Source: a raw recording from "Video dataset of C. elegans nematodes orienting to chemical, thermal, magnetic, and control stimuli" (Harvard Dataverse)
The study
The authors film groups of adult C. elegans on agar in chemical, thermal or magnetic gradients or fields and in matching controls, to compare their migration strategies from tracked positions.

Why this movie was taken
It is one of several repeats of a magnetotaxis control in which coils cancel the Earth's magnetic field in the arena. Nominally 20-30 wild-type (N2) day-1 adults are placed together in a droplet at the centre of a 10 cm agar square; they can crawl away only once it is absorbed, at an unrecorded time. There is no fluorescent marker: worms are small bright curves in a single greyscale view. Only the central ~36 mm is seen (roughly 56 µm/pixel, inferred). 360 frames, 5 s apart, about 30 min (inferred; no timestamps). Body undulations are not resolved, clumped worms merge, and worms may leave or re-enter the view. Orientation in the image is unknown. Background subtraction dims static features and worms that stay put, and leaves dark halos around clumps; fixed dark marks are taken to be plate features, reflections or pen marks.

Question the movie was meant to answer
How do worms move and distribute from the release point, and in which directions, when no magnetic field is available?

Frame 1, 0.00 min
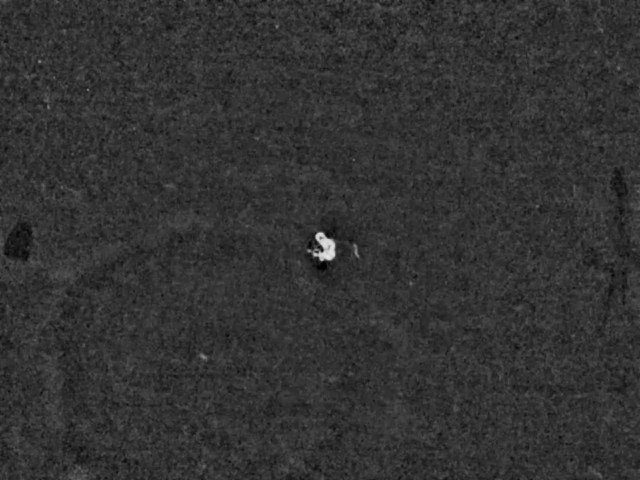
The system is a group of day-1 adult *C. elegans*, each about 1 mm long. On agar, a worm crawls by passing dorsoventral bends along its body: cholinergic motor neurons contract the muscle on one side while GABAergic neurons relax the other. A thin water film holds the worm against the surface and gives it traction. Known behaviour combines forward runs with reversals and sharp omega turns, and sensory neurons bias these into taxis. Magnetic orientation has been reported to need the AFD neurons, though that is disputed. With Earth's field cancelled, worms without another cue should disperse with no shared heading, so this control tests whether residual gradients, handling or the worms' own interactions create one.

The group is still mostly at the release point. Many bodies merge into a bright mass under 2 mm across, with a loop at one edge that is probably a curled worm, so they cannot be counted. Surface tension in the remaining droplet probably holds them together, although a drying film or mutual contact could do the same. One worm-sized, gently curved body lies within 2 mm of the mass, probably an early leaver, so the liquid may already be releasing animals. A single frame gives neither its speed nor its heading, and the faint distant specks cannot be confirmed as worms.

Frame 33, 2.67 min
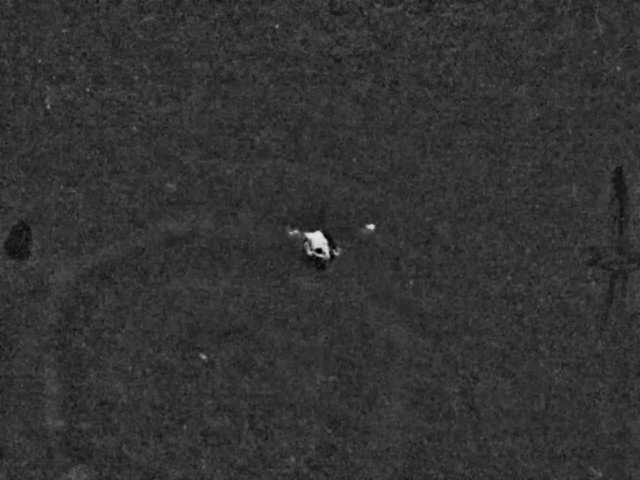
The worms are active but mostly still held at the release point, and escape is slow and one at a time. The clump's outline changes continually as bodies push and bend, yet it stays about 2 mm across, so immobility does not explain the delay. Residual liquid probably still limits traction, although contact between worms could also hold them.

The early leaver is confirmed as a crawling worm. It first moved little while folding into a tight V, then straightened and travelled roughly perpendicular to its line from the clump, and by the end was compact again and had slowed. This probably reflects a turn, a forward run and another bend, as in local search after food removal, but head and tail are unresolved, so reversals cannot be excluded. It is now about 3 mm from the clump. A second thin body has just appeared on the opposite side of the clump, probably leaving. Two animals on different sides give no evidence of a shared heading.

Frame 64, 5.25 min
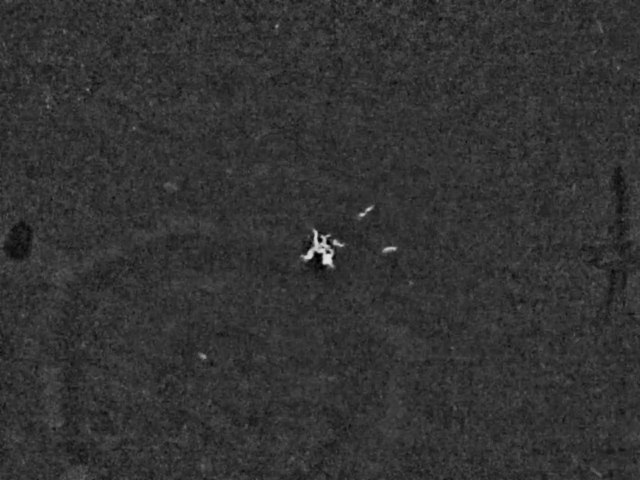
The group is loosening as some worms regain efficient crawling, which suggests that the liquid's hold is weakening. Two more worms, probably including the thin body seen at the last note, were already 4-5 mm from the clump on different sides within about 25 s, so escape is not strictly one at a time.

One ran about 0.2-0.25 mm/s to nearly 11 mm, then backed up by almost 2 mm in about 20 s before resuming nearly the same course and leaving the view at about 4.8 min. Backing along its own track is probably a reversal, although head and tail are unresolved. The other looped round the clump, reaching almost 6 mm, and curved back; it now lingers about 3 mm out, near the early leaver, which is still within 4 mm. The lingerers' repeated bending and changes of course fit local search, while the first animal behaved like a disperser with one interruption; identities are inferred.

The clump was compact at mid-interval, then opened into an open network with bodies reaching outward on several sides. Falling surface tension probably now lets bodies extend, although contact may still hold them. Two lingerers on one side do not establish a shared heading.

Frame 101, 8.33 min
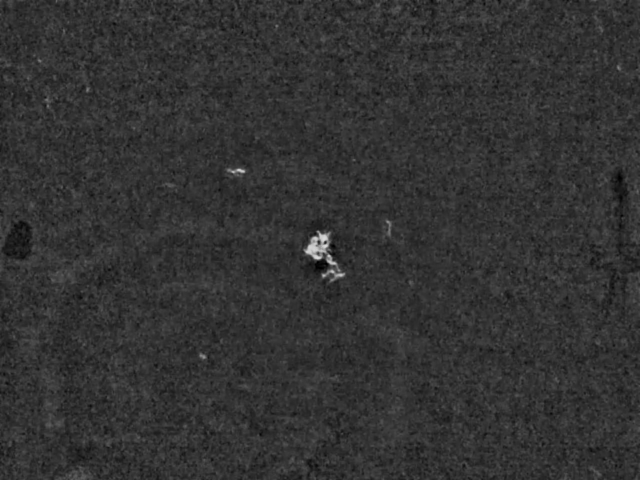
The clump is still gaining and losing its hold: it opened, drew back by 6.83 min into a dense oval about 1.5 mm across, then stretched into a chain of bodies reaching more than 3 mm end to end. This recompaction weakens my earlier suggestion of a steadily weakening liquid hold. Water films between bodies probably still pull them together, while pushing worms open the group intermittently. N2 aggregates little by choice, so capillarity seems likelier than social attraction. The outermost bodies may be leaving, but separation is unclear.

Outside, one worm, probably one of the two lingerers, doubled back at least once, then covered about 5 mm in the last 30 s, roughly 0.16 mm/s, ending 6 mm away. It may be shifting from local search to dispersal, although one run could be chance. The other stayed 4-5 mm out, nearly stopping before moving again. The chain extends roughly opposite the runner, so no shared heading is evident.

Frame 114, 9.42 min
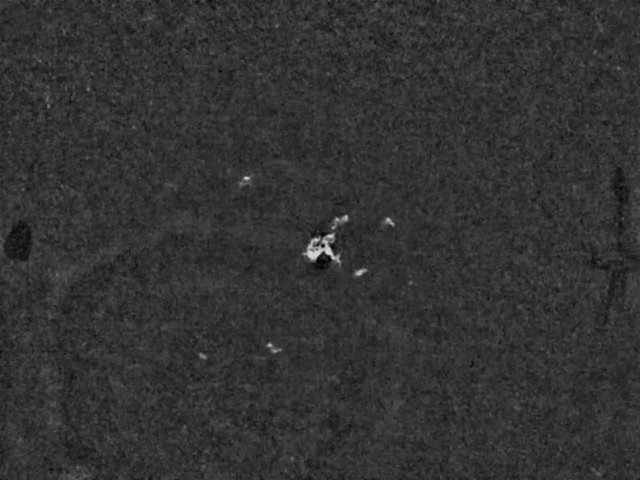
The clump is losing worms faster. The chain of bodies has broken up, and one worm, first clear beside the core at 9.00 min, covered almost 3 mm in 10 s from 9.08 min, about 0.3 mm/s. That speed shows that its motor circuit works well and suggests the surrounding liquid, rather than weak drive, delayed it. It then slowed and bent about 6 mm out. A worm from the chain also separated but moved only about 0.02 mm/s, possibly still turning or dragged by a wet film. A new branch has grown on another side, and its outermost body now looks nearly or fully detached. About 2 mm of tangled bodies still remain.

The earlier runner went outward for about 10 s more, then doubled back and wandered, ending slightly nearer the clump. This weakens my suggestion that it had switched to dispersal, and fits continued local search. The lingerer bent but stayed about 4 mm out. Worms now occupy several sides, as expected without a shared cue, though they are few.

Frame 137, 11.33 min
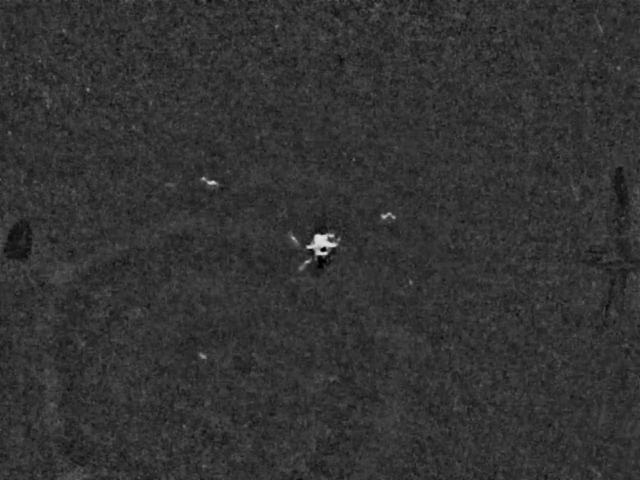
Escape remains reversible, although one worm has now got away, so my earlier claim that the clump was losing worms faster holds only in part. The branch that looked nearly detached was mostly drawn back by 9.75 min, and another thin body beside it at 10.33 min was soon gone. The slow worm from the chain crept to about 3.5 mm, coiled, came nearer, and by 11 min was gone as an arm appeared on that side of the clump. It probably rejoined, although merging hides its identity; a chance encounter during local search is more likely than attraction. By 11.33 min two slender bodies lie just off the opposite side, probably new leavers.

The fast worm reached 9 mm, doubled back to about 7 mm, then ran out again at about 0.25 mm/s and left the view near 11.1 min, nearly 13 mm out. The earlier runner wandered to within 5 mm, then swung away and covered nearly 5 mm in 40 s. Such alternation fits runs broken by reorientations. The lingerer moved little, 4-5 mm out. Headings still share no direction.

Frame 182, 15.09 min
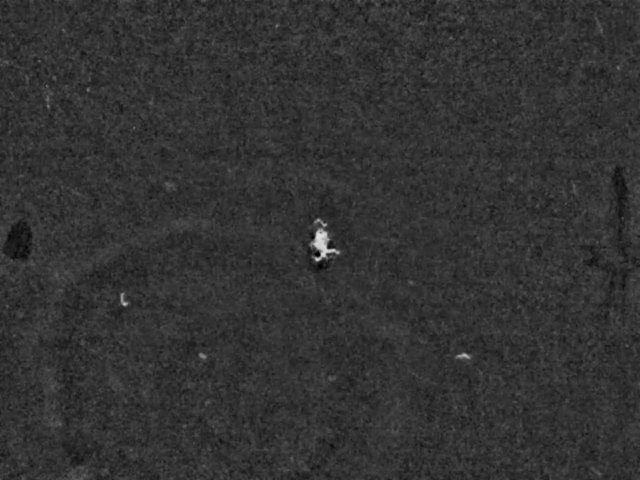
Three of the worms outside now travel far, while the earliest leaver is caught again by the clump. The earlier runner wandered briefly, then covered about 9 mm in 45 s, roughly 0.2 mm/s, turned near the limit of the view almost 20 mm out, and left it at about 13.8 min. One slender leaver curved round and then reached about 11 mm before slowing into a sharp bend; I call it the curving leaver. The other skirted the clump to the opposite side and went on to about 10 mm; I call it the skirting leaver. In N2, reorientations driven by chemosensory neurons such as AWC and ASK decline over roughly 15 minutes off food, so longer travel fits, although an abrupt switch shows in only about half of worms [PMC12310198] and time off food is unknown.

The lingerer, out since the start but never beyond about 5 mm, passed about 1 mm from the skirting leaver near 12.8 min without joining it. It then moved steadily back, lay beside the clump from about 13.3 min and had merged by about 14.5 min. Release is still reversible even after a long absence. The clump compacted to about 1.5 mm, then reopened, with one body now nearly detached. The outgoing paths diverge widely, showing no shared heading.

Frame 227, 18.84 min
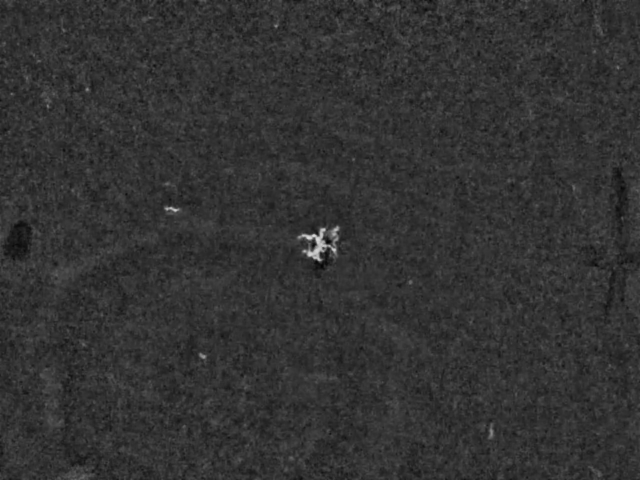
The two outside worms keep travelling but also keep changing course, which weakens my suggestion that they had settled into longer travel. The curving leaver made only about 0.5 mm of net progress before 15.67 min, covered roughly 4 mm between 16.34 and 17.00 min, then turned inward to under 8 mm and out again; it ended about 9 mm from the clump, closer than the nearly 12 mm at the start. The skirting leaver moved outward from about 10 to 14 mm by a bent route: its best run made about 0.1 mm/s, and it then doubled back by some 2.5 mm. Reorientations become rarer off food but do not stop, so such paths remain plausible for N2.

At the release point, the body that looked nearly detached was drawn back by 15.67 min. Another reached out, curled just clear of the group near 17.9 min and was drawn back by 18.4 min. The clump has opened into a branched network about 2.5 mm across, with no clear new escape. Thin water bridges probably let worms extend but still restrain them. The two outside courses share no heading.

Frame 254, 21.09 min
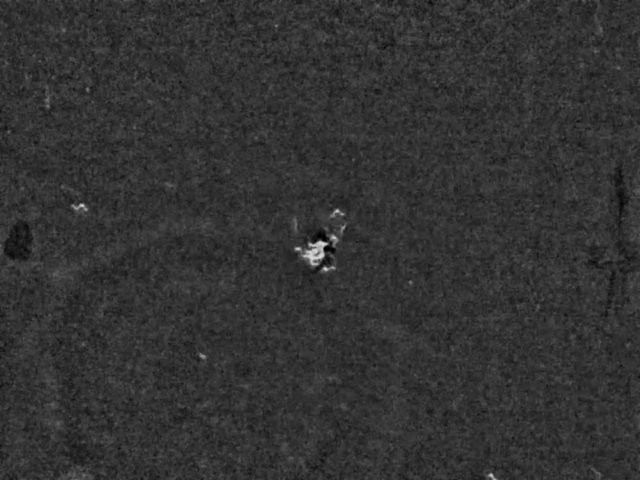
Several worms are now breaking the clump's hold, but release remains reversible. One body extended at 19.59 min and was clear of the group by 20.00 min. It then curved around the clump and was no longer separate by 20.67 min, so it probably rejoined. Because there had been a gap, its own turning probably brought it back, with water films perhaps recapturing it on contact; attraction cannot be excluded. On another side, an arm lengthened from 20.34 min and broke up, leaving a bent worm over 2 mm out and a thinner body behind it. Another faint, thin body lies off a different edge, probably also leaving. The core drew together to about 1.5 mm.

The curving leaver ran about 3 mm outward, stalled, compacted at 20.00 min, then ran about 2 mm in 20 s on a changed heading before slowing again, ending nearly 14 mm out. This fits an omega-like turn between runs. The skirting leaver doubled back briefly, then reached the edge of the view about 16 mm out. Their courses still diverge.

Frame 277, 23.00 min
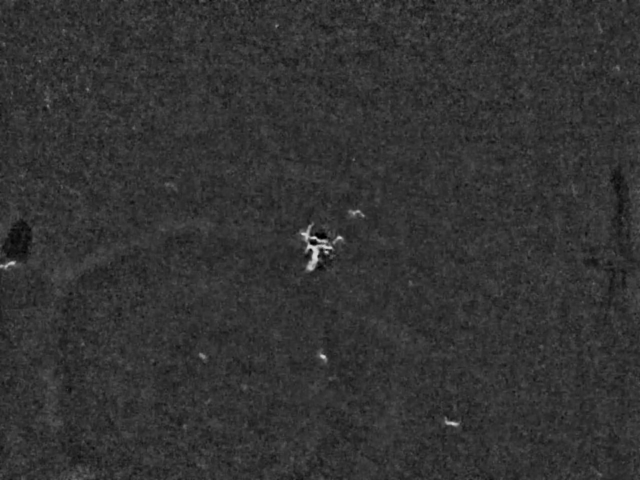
At least one worm has made a clean escape. A body clear of the clump by about 21.6 min turned and then ran at about 0.1 mm/s, ending nearly 6 mm out on another side. Once free of the clump, it crawled steadily, which supports restraint at the release point rather than weak motor drive. The bent worm seen earlier moved back along the clump and had merged by about 22.1 min. A second outside worm, now about 3 mm out, came from an arm on another side and was clear by 22.4 min. The two thin bodies I called probable leavers were drawn back by about 21.7 min, so their escape is not supported.

The clump closed into a ring and then reopened into branches about 2.5 mm long, so films or contact probably still bind it.

The curving leaver bent in place for nearly a minute, then ran about 5 mm to the edge of the view. The skirting leaver instead turned back, first slowly, then faster, ending about 12 mm out. Such opposing turns fit unguided search, with no shared heading.

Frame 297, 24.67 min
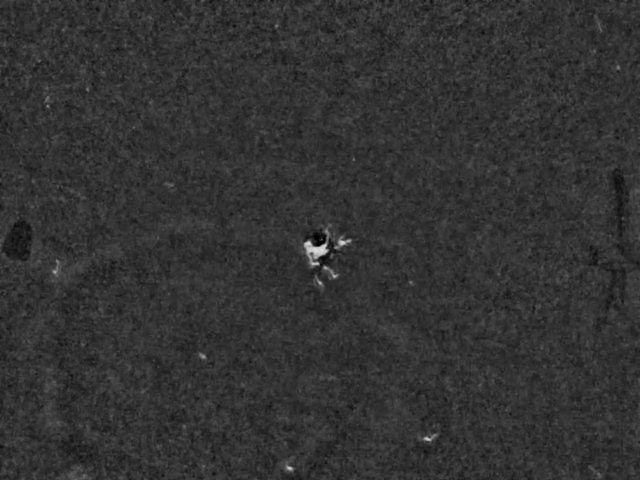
The worms outside keep searching in uncoordinated runs and turns, while release from the clump remains reversible. The clean escaper moved out, compacted near 23.59 min as in a sharp bend, then turned partly back toward the clump before curving outward again at about 0.12 mm/s, ending 12-13 mm out. Such a turn between runs fits an omega bend or reversal, neither of which is resolved here. The curving leaver turned back from the edge of the view, ran about 3 mm inward by 24.09 min, then made little net progress. The skirting leaver bent repeatedly but stayed about 12 mm out.

At the release point, the second outside worm was gone by 23.59 min and probably rejoined, while another body reached out on a different side and was withdrawn by 24.09 min. The core then tightened, yet by 24.67 min two slender bodies lay just off one side and a thicker one off another. Pushing worms probably stretch the films or contacts again, but earlier recaptures mean these are not yet escapes. Outside headings still share no direction.

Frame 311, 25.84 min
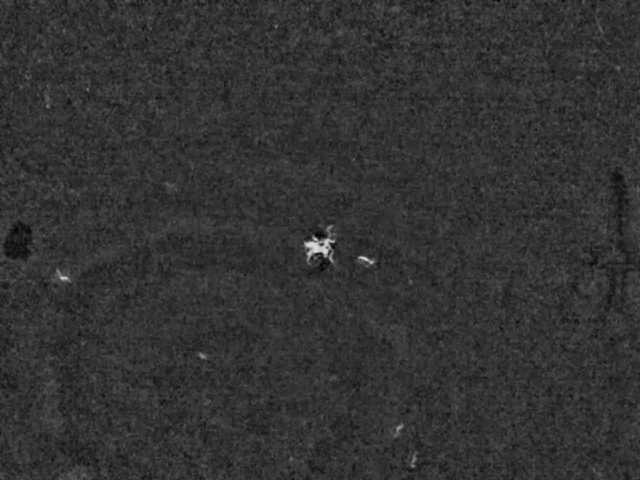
The clump still catches bodies and lets them go. Of the bodies beside it at 24.67 min, all were drawn in or lay against the core by 25.25 min, and another body, clear of the core from 24.84 min, was gone by then too, so none is a confirmed escape. Wet films or contact probably drew them back. By 25.67 min, a bent worm had separated where an arm had reached out. It ended about 2.5 mm away, moving about 0.08 mm/s, a clearer break but still within recapture range.

The clean escaper left the view after 24.84 min. A worm that appeared near the same edge at about 25.3 min then ran inward at about 0.1 mm/s. It is probably the same animal, since the gap fits a similar speed. The skirting leaver ran about 2 mm, then nearly stalled; these two ended under 2 mm apart, possibly by chance. The curving leaver compacted and doubled back, with under 1 mm net progress. Such runs and turns still fit local search, with no shared heading.

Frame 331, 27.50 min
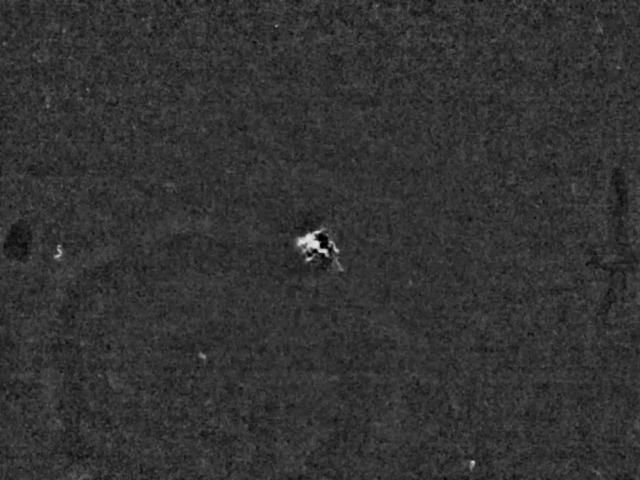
Even a worm that broke well clear can still be recaptured, so the separation at 25.84 min was not an escape. That animal drifted to about 3 mm out, then turned back and by 26.42 min lay end to end with a second body or arm reaching from the clump. By 26.67 min only a shorter arm remained, so it probably rejoined. Its own turn probably brought it back, with water film or contact then holding it, although attraction is not excluded. The clump loosened again, and by 27.50 min two slender bodies lay along that side, still within reach.

Of the two worms that had come close together, the skirting leaver crossed the edge of the view by 26.09 min, so their meeting led to no lasting association. The other, probably the clean escaper, made little progress, curled at 26.67 min, then ran about 4 mm outward at about 0.1 mm/s before slowing nearly 15 mm out. The curving leaver shifted back and forth by about 1 mm, as in short reversals, then moved about 1.5 mm on a new heading. Turns still separate runs, and no heading is shared.

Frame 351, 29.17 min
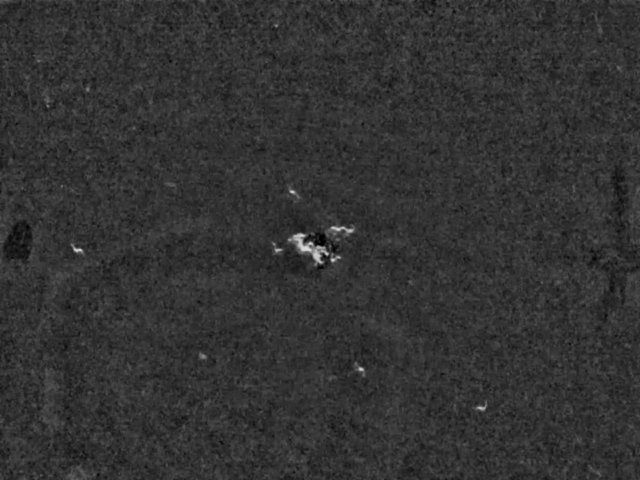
The clump is now losing worms on several sides, and one has made a clear escape, so release is probably easing, although earlier recaptures make that tentative. A thin body beside the clump at 28.09 min ran outward at a fairly steady 0.08 mm/s and ended about 7 mm out, farther than any worm that later rejoined had been. On another side an arm became a separate worm by 28.59 min, but by 29.17 min a longer, wavy shape lay closer in. That worm had moved back and met an arm end to end. Two more bodies, about 2 and 3 mm out, appeared on other sides by the end. Thinning water films may now yield more often to pushing bodies, though chance timing is possible.

The distant worm left the view near 27.6 min, and within half a minute it, or another that had gone out by the same edge, came back in and ran inward at 0.1-0.2 mm/s before slowing and turning, ending about 12.5 mm out. The curving leaver also doubled back, moving about 1.5 mm inward. The leavers' directions differ, again showing no shared heading.

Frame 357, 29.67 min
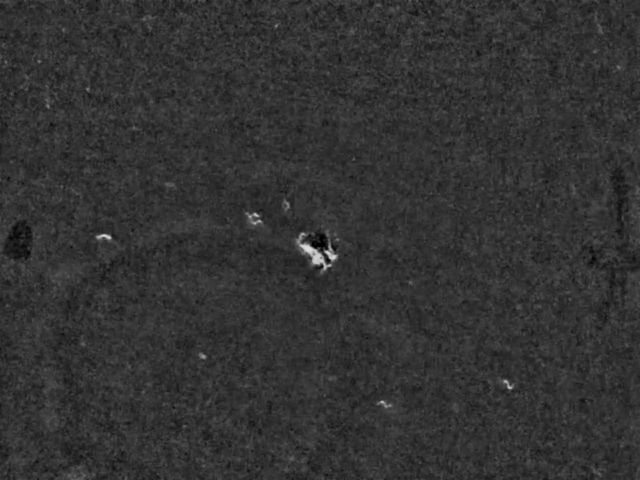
The clump is releasing some worms while reclaiming others, so the easing of release stays partial. The clear escaper kept running, bending its course without turning back, at about 0.08 mm/s to over 9 mm out, which confirms that a freed worm has effective locomotor drive. On the opposite side of the clump, the body about 2 mm out lay near an arm at 29.34 min. A long broken chain then moved away and resolved into what look like two wavy bodies side by side, nearly 4 mm out. They are probably two worms leaving in contact, with a shared water film or chance keeping them together. The long wavy shape was drawn back within about 10 s and its remnant arm was gone by the end, so it probably rejoined. The core tightened again to about 2 mm. Another outside worm shifted back and forth, then curled about 3 mm out, as in a reorientation.

The curving leaver paused, then crept inward to about 12 mm, while the distant worm kept crawling on a curving course 12-13 mm out. Headings remain unshared, as expected of unguided search.

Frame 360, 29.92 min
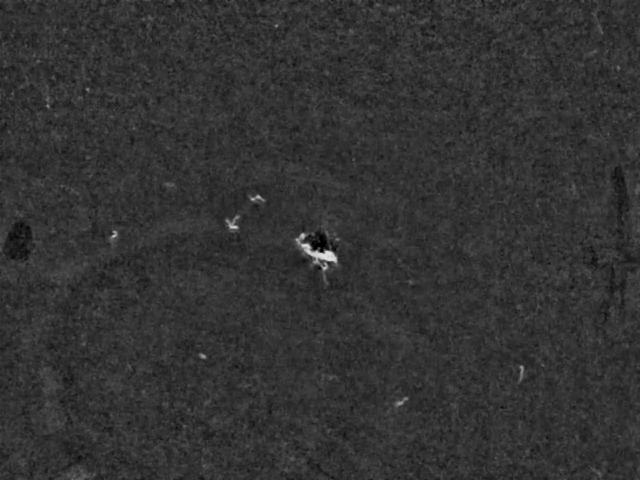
More worms are now crawling out of recapture range, although many remain held in the clump to the end. The worm curled 3 mm out straightened by 29.75 min and ran about 0.11 mm/s to 4.5 mm, as expected after a reorientation. The two probable worms in contact travelled about 0.08 mm/s to 5 mm, changing from side by side to a joined V; a water film probably couples them while both still propel, though a chance crossing is possible. All three took a similar side. Their closely timed departure could explain that, so it is weak evidence for a shared cue.

On the opposite side of the clump a thin body reached out by 29.75 min but still looks tethered. The clear escaper advanced more slowly, to nearly 10 mm, and the distant worm kept curving, about 13 mm out. The curving leaver bent sharply and made about 0.6 mm of inward progress, ending under 12 mm out. Across the view, courses still differ, so the movie supports mainly unguided search limited by slow, reversible release; so few worms cannot exclude a weak bias.

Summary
Each worm crawls by passing muscle-driven bends along its body, with a thin water film providing traction. Forward runs alternate with turns. Here, leaving the release point was the main limit on dispersal. The worms in the clump kept pushing and bending for 30 min, stretching the clump into chains (8.33 min), rings and branches before it tightened again. Release was slow and often reversed: bodies that had separated returned and merged at about 11, 14.5, 20.67, 22 and 26.5 min. Residual liquid or films between bodies probably held them, although contact or social attraction is not excluded. Worms that got free moved well, at up to about 0.3 mm/s (about 3 and 9 min). Outside, they mixed runs, pauses, sharp bends and doubling back. Three left the view for good or without a recognisable return (about 4.8, 11.1 and 13.8 min), and others crossed its edge after 24.84 min. Clearer escapes came near 22 and 28-30 min. About six were outside in view at the end; if 20-30 were released, most of the rest probably remained clumped, but they cannot be counted.

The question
The movie answers this partly. The worms that left spread by winding, interrupted paths with no sustained common heading, as expected of unguided search. The seven animals that could be followed past 8 mm did so on bearings that all fit within about half of the compass. Seven random bearings would do that about one time in nine, so neither uniform headings nor a weak bias is excluded. At 29.92 min the worms outside fell into two broadly opposite groups, three of them recent leavers on a similar side, which their closely timed departure could explain. Identities are inferred and worms are lost at the edge. Nor is slow release a fixed result of removing the field: another field-cancelled repeat had nearly emptied its release point by 30 min, while a third, and a sham-current control, still held a clump. Without a field-present comparison, this movie cannot show what removing the field changed.

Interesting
1. Worms that had separated were recaptured, most after going no more than about 3.5 mm, but the earliest leaver wandered up to 5 mm out for over 12 min before it merged again. Their own turning may bring them back, with capillary films then holding them. I am confident that merging recurred, but not of its cause. Varying droplet volume or drying time, and comparing N2 with aggregating *npr-1* mutants, would separate capillarity from attraction.

2. Three worms that left in the first 10 min held 0.2-0.3 mm/s over 20 s at their fastest, whereas the worms followed later did not exceed about 0.15 mm/s. The earliest leaver was the exception, never faster than about 0.06 mm/s. Time off food, prolonged confinement or a changing agar surface could slow later worms, or the most vigorous worms may leave first. Confidence is low because few runs were measured. Releasing single worms after set delays, on fresh and aged agar, would test this.

3. Two probable worms left together and stayed in contact for a few millimetres (29.67-29.92 min). A shared film may couple their movement, or their paths may simply have coincided. Confidence is low to moderate. Higher-resolution filming of differently labelled worms on wetter and drier agar would show whether contact persists and whether their bends synchronise.

